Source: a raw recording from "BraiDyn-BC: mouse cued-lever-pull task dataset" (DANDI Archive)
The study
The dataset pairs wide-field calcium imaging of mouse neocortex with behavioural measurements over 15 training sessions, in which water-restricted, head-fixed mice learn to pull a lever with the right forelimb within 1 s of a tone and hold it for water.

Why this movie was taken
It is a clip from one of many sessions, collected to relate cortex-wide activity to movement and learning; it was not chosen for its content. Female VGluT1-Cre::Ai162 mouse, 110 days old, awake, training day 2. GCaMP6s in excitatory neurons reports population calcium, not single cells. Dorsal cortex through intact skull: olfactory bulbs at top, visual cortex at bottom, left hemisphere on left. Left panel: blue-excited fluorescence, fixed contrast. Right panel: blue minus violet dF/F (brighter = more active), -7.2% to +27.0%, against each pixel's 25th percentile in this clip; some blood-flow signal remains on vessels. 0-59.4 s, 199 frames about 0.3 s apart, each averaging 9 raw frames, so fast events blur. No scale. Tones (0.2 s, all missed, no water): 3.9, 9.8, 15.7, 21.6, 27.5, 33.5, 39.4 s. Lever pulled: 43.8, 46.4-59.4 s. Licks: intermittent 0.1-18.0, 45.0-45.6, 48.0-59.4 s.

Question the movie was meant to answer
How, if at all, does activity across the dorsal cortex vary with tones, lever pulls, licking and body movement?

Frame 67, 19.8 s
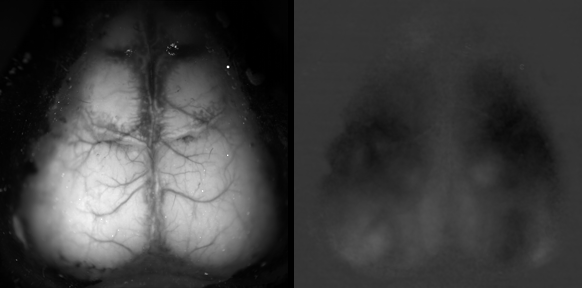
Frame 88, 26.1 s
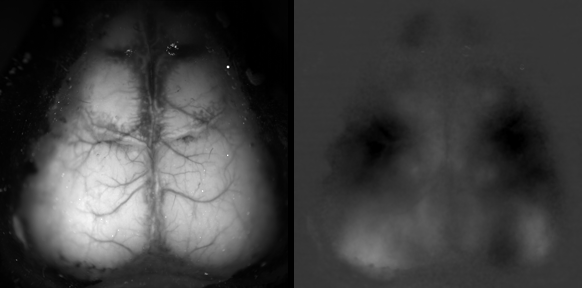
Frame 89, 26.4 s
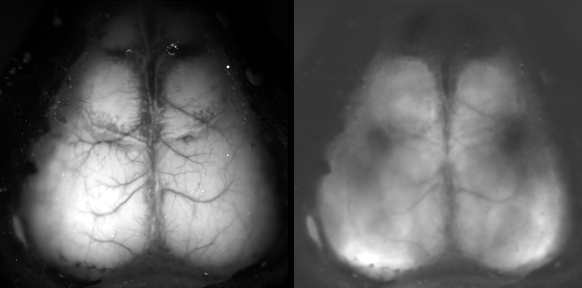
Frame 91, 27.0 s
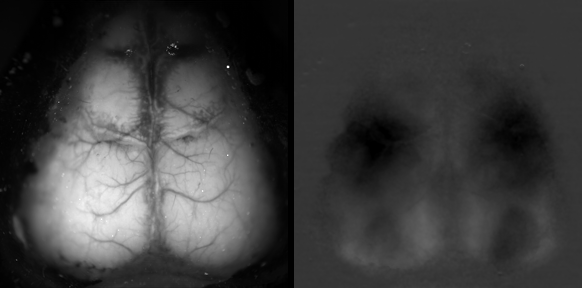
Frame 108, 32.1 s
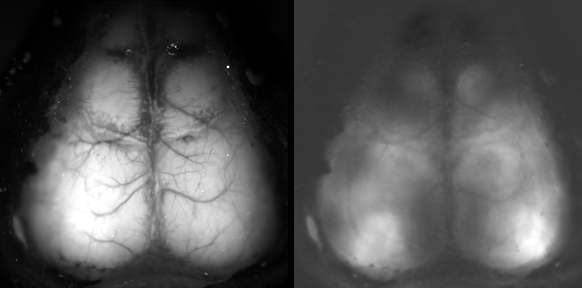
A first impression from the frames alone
A single cortex-wide synchronous event during stillness. At 26.4 s frontal, midline, retrosplenial, somatosensory and visual cortex rise together within one 0.3 s frame, and the event is gone by 27.0 s. It is the only event in the clip that recruits nearly every area, including the medial somatosensory region that stays low in most visual surges. The notes measured an 11-15% raw gain in cortex against about 2% in the bulbs and specks, which argues against lighting. There was no tone, lick or pull, and body movement was low. An arousal pulse, a twitch or an abnormal synchronous discharge of the kind known in some GCaMP6 lines are all possible (inference).

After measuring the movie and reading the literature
Half-second flash across a mouse's cortex
Once in this one-minute clip, with no recorded tone, lick or lever pull, almost the whole visible cortex of a mouse lit up together for about half a second; the flash is real, but its cause is untested and similar flashes in other clips mostly came with licks or pulls.

The cause of this event cannot be tested here: that needs 30 Hz frames, face, body and pupil video, and ECoG. What can be tested is whether it is real. It is.

At 26.4 s, away from any recorded lick, pull or tone, nearly all visible dorsal cortex brightened together. Raw blue fluorescence rose 12.3% in one frame, against 7.4% for the next step in the clip. Every cortical pixel rose by more than 3%, and all areas measured gained about 9-18%. It was essentially over by 27.0 s. This is one event in one clip of one mouse.

The calcium-insensitive violet signal moved 0.09%, within its SD of 0.51%. The bulbs rose under 2%, dim corners rose as glare from cortex predicts, and the image did not shift. The rise is in the raw panel, so subtraction did not make it. Averaging nine raw frames could hide a moving front, and a one-minute excerpt cannot show rarity.

Several results narrow the first description. At 21.0-21.3 s, 98-100% of pixels also rose, about half as strongly in the first frame, so the event is not the only one to recruit nearly every area. Up to 23% of the rise was present a frame earlier. "Stillness" rests on a 2 s load mean; 8 of 13 jumps at actual licks or pulls in the other clips also sit in bins of 0.7 or less.

In five other movies, 13 of 14 comparable jumps were within 0.3 s of a lick or pull, against 7.5 expected by shifting times (p=0.0035). Half came from one mouse. In the main clip, however, 0 of 2 were; with them the count is 13 of 16 (p=0.03), or 9 of 11 at a stricter threshold (p=0.09). The association therefore supports, but does not establish, a movement cause here.

My inference is an unrecorded twitch or startle with brief arousal change (about 45%), with an internally generated resting transient close behind (about 37%). PMC10592480, the nearest paper opened, reports both broad activation at twitches and strong resting fluctuations. An interictal-like discharge (about 15%) fits the isolated amplitude but not the visual-margin peak, the ordinary width or the single occurrence, compared with PMC5604087. Ai162 was not among the genotype rows I saw.

The keyword search of the source paper found no report of it. It remains a real, single event of a known kind.

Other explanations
(a) Internally generated quiet-rest transient without movement, about 37%. For: no contact; low load over 24-30 s; activity falls to the clip minimum near 28-29 s; 0 of 2 main-clip jumps at a contact; a weaker jump in another mouse at 39.0 s with load 0.1. Strong resting fluctuations are known (PMC10592480). Against: a twitch cannot be excluded. A coincidence of ordinary surges is a variant: ten components fitted without the event explain 98.5% of frame 89, but a scaled sum of frame 71 and visual surges misses the pattern around the mean (centred R2 below 0).
(b) Interictal-like discharge of a GCaMP6 line, about 15%. For: over 10% dF/F, brief, bilateral, isolated in amplitude among the clip's narrow peaks (prominence 14.8, next 9.7), mean-removed map correlation with its closest match only 0.61. Against: PMC5604087 describes recurrent stereotyped events at about 0.1-0.5 Hz, antero-lateral, typically absent in visual cortex; here 1 in 60 s, visual margins brightest, width ordinary, and a larger jump (20.5%) occurs at a tone and pull in another mouse. One event cannot form or refute a cluster.
(c) Illumination, motion or blood-flow artefact, about 3% or less: flat violet, near-flat bulbs, no shift, background predicted as glare.

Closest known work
Nearest: PMC10592480 (passages opened), wide-field imaging in awake mice. Same: startle or twitch events give transient broad sensory activation; strong fluctuations in quiet rest. Differs: jRGECO1a, running wheel. Left as new: at most one all-area half-second event, visual and retrosplenial cortex included, in a VGluT1-Cre::Ai162 mouse.
PMC5604087 (passages opened): GCaMP6 epileptiform events. Same: brief, bilateral, large. Differs: recurrent, antero-lateral; Ai162 not among the genotype rows shown.
PMC13326863 (passages opened): spontaneous whisker and body twitches with pupil dilation. Same: a possible trigger. Differs: neural data from auditory cortex.
PMC5786066 (passages opened): widespread transients at arousal drops. Differs: monkey and human, fMRI time scale.

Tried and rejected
Lighting gain: flat violet, bulbs under 2%. Background excess at top left: glare once four cortical areas are regressed. Shift: at most 0.04 px. Uniqueness in the clip: rejected, frames 71-72. Special width: rejected. Simple sum of other surges: misses the pattern around the mean. Blood-flow response afterwards: violet dips at most 0.4%, then rises; uninformative. Tone-evoked: next tone 0.95 s later.
Processing: the rise is in the raw left panel, so subtraction and baseline choice did not create it. Averaging 9 raw frames can hide a spreading front or several brief peaks, so synchrony and true width are not established. Taking one minute from a 54,000-frame session means rarity is not established.

